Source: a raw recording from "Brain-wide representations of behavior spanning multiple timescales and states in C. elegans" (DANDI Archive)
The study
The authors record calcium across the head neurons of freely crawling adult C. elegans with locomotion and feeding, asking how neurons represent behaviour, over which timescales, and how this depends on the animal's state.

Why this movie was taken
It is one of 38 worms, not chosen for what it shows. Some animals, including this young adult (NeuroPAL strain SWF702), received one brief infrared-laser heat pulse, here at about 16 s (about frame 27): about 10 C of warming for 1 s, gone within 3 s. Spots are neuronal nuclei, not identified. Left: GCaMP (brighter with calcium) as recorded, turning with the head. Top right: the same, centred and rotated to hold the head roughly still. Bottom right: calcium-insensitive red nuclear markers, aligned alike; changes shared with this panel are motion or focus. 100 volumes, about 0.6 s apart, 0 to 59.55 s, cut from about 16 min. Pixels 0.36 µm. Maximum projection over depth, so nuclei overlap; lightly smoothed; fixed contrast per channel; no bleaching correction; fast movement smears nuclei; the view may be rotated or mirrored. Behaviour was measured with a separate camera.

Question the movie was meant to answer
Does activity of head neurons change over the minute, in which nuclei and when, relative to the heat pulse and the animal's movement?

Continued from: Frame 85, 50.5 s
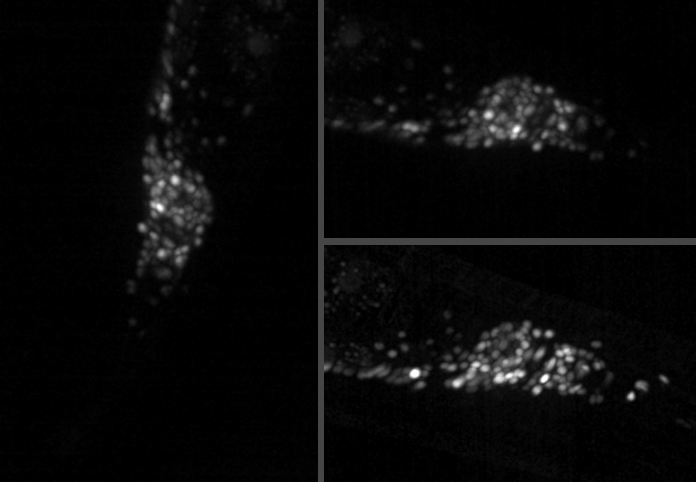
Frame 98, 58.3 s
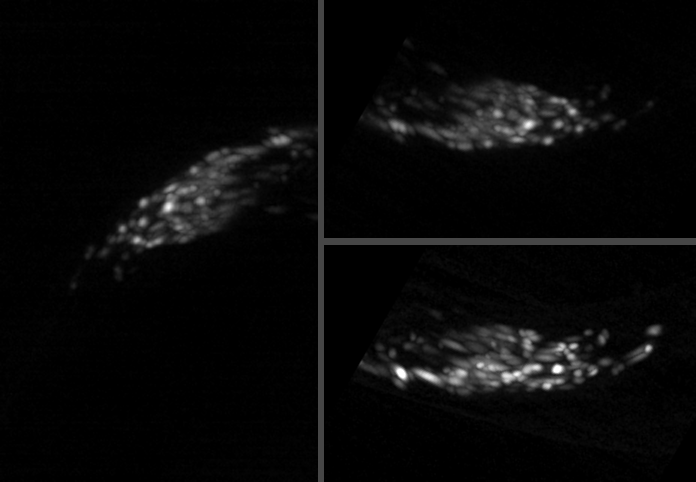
The worm makes a short reversal, crawls forward again, and then begins another fast body movement, about 35 to 42 s after the pulse. From 51.1 to 52.3 s the head slides tailward by nearly 20 µm without changing its heading, and the neck counterbends to 52.9 s. The behaviour record counts a reversal from 51.2 to 53.6 s. By 54.1 s the head has returned noseward and the neck is nearly straight behind a trail-side nose bend, the order of forward waves. At 57.1 and 58.3 s nuclei streak roughly along the body axis in both channels as a counterbend forms. The record is still forward until almost the last of these, so the streaks probably span a forward movement and its reversal.

The short reversal moves only part of the network. Both rear neurons dim in GCaMP by 52.3 s, and the front-part neuron with the brightest red marker dims too, then recovers by about 55 s. The mid-cluster neuron stays brightest throughout. The trail-side front-edge neuron rises only slightly relative to red, far less than in the two longer reversals. It may need several seconds of backing to build up, or a stronger command than this short reversal carries.

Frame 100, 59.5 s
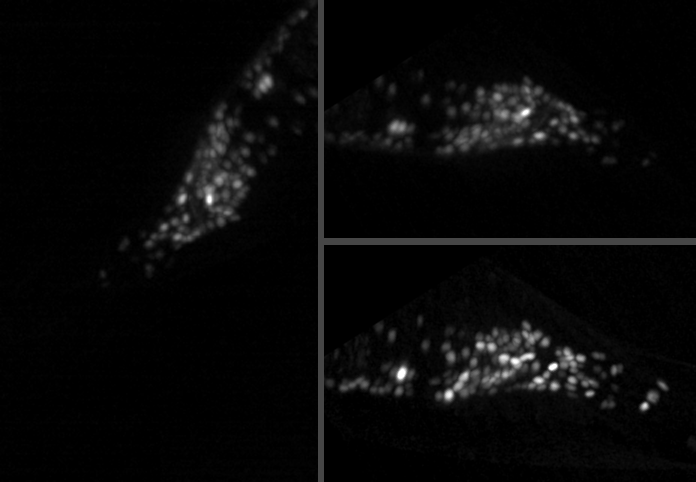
The worm has begun another reversal, about 43 s after the heat pulse, and reverses its bend within one volume. The counterbend of 58.3 s becomes a trail-side bend by 58.9 s, when the head has shifted tailward in the raw view, and by 59.5 s the neck is nearly straight behind a trail-side nose and the head has rotated. The behaviour record starts this reversal at 58.4 s, which agrees with the tailward shift.

The mid-cluster neuron stays brightest in GCaMP. The trail-side front-edge neuron is a little brighter at 59.5 s, with no matching rise in red, but this is one volume and a small change. It may be the start of the build-up seen in longer reversals. The front-part neuron with the brightest red marker dims again at the same time. Over the minute the same cells swing in opposite directions with travel, after the heat and without it, favouring persistent motor state over temperature alone.

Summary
The worm's head neurons turn sensory input and ongoing state into motor commands. In other work, separate neuron sets support forward crawling and reversal, while head motor neurons drive the bends.

Before the heat, the worm crawled forward at 0.06 to 0.10 mm/s and two rear-cluster neurons led in GCaMP. It lurched at 14.4 s. With the pulse at about 16 s it began a reversal that the behaviour record dates from 16.2 to 25.3 s; motion smeared every nucleus at 16.8 s.

By 17.4 s the outermost rear neuron (its companion was already fading) and two front-part neurons, one of them carrying the brightest red marker there, had dropped sharply. A mid-cluster neuron brightened by 19 s, and a trail-side front-edge neuron climbed until about 22 s. After forward crawling resumed, the front neurons recovered within about 3 s, the front-edge cell faded from 28 s and the rear pair returned by 32 s. A spontaneous reversal (36.7 to 41.5 s) repeated the switch without heat, and forward crawling undid it by about 47 s. A short reversal (51.2 to 53.6 s) lowered the forward-associated cells but barely raised the front-edge one. Another began at 58.4 s. The network therefore alternates between two activity sets that go with direction of travel, and the heat probably triggered one switch.

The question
Yes, in a few nuclei rather than across the head. Rear pair and front-part neurons are bright in forward crawling and fall in reversals; the front-edge neuron, with part of the bright mid-cluster spot, does the opposite. Red at these sites is nearly steady. These traces match recorded reversals better than the same record shifted in time. The pattern follows movement: it outlasts the warming by many seconds and recurs without heat. In an unheated worm, a mid-cluster neuron likewise rose and a rear one fell in reversals. Separately, head-wide GCaMP dipped at 16.2 s, probably a direct effect of warming on the indicator.

Smearing at 16.8 s hides the onset. The mid-cluster neuron sits at the display ceiling for about 10 s after 19 s, as does the outermost rear neuron before the pulse. Nuclei overlap in depth, and one pulse cannot establish cause. Pharyngeal pumping was about 0.2 per second for the first 12 s and zero afterwards, so it had stopped before the heat.

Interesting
1. A cell that builds up with reversal. The front-edge neuron about doubles over 6 s of backing after the heat and rises by about half in the 5 s spontaneous reversal, but changes little in the 2.4 s one, and needs about 10 s to fade. It may accumulate reversal duration or strength, although slow nuclear calcium would contribute. Moderate confidence. Test by identifying it with NeuroPAL and relating its peak to reversal length over the full recording.

2. Opposed sets with different speeds. After the first reversal, front-part neurons recover in about 3 s but the rear pair needs about 6 s, suggesting one set follows direction and the other a slower forward state, perhaps through mutual inhibition. High confidence in the opposition, low in the mechanism. Test by aligning identified cells to measured velocity, then silencing one set.

3. A change before the heat. One rear neuron fades from about 11 s, and mid-cluster and front-edge cells decline through the baseline while other nuclei hold or rise, so bleaching is unlikely. The network may already have been drifting when heat struck, perhaps still recovering from an earlier reversal. Moderate confidence in the falls, low in their meaning. Test with pulses timed to forward crawling or reversal, plus unheated controls.

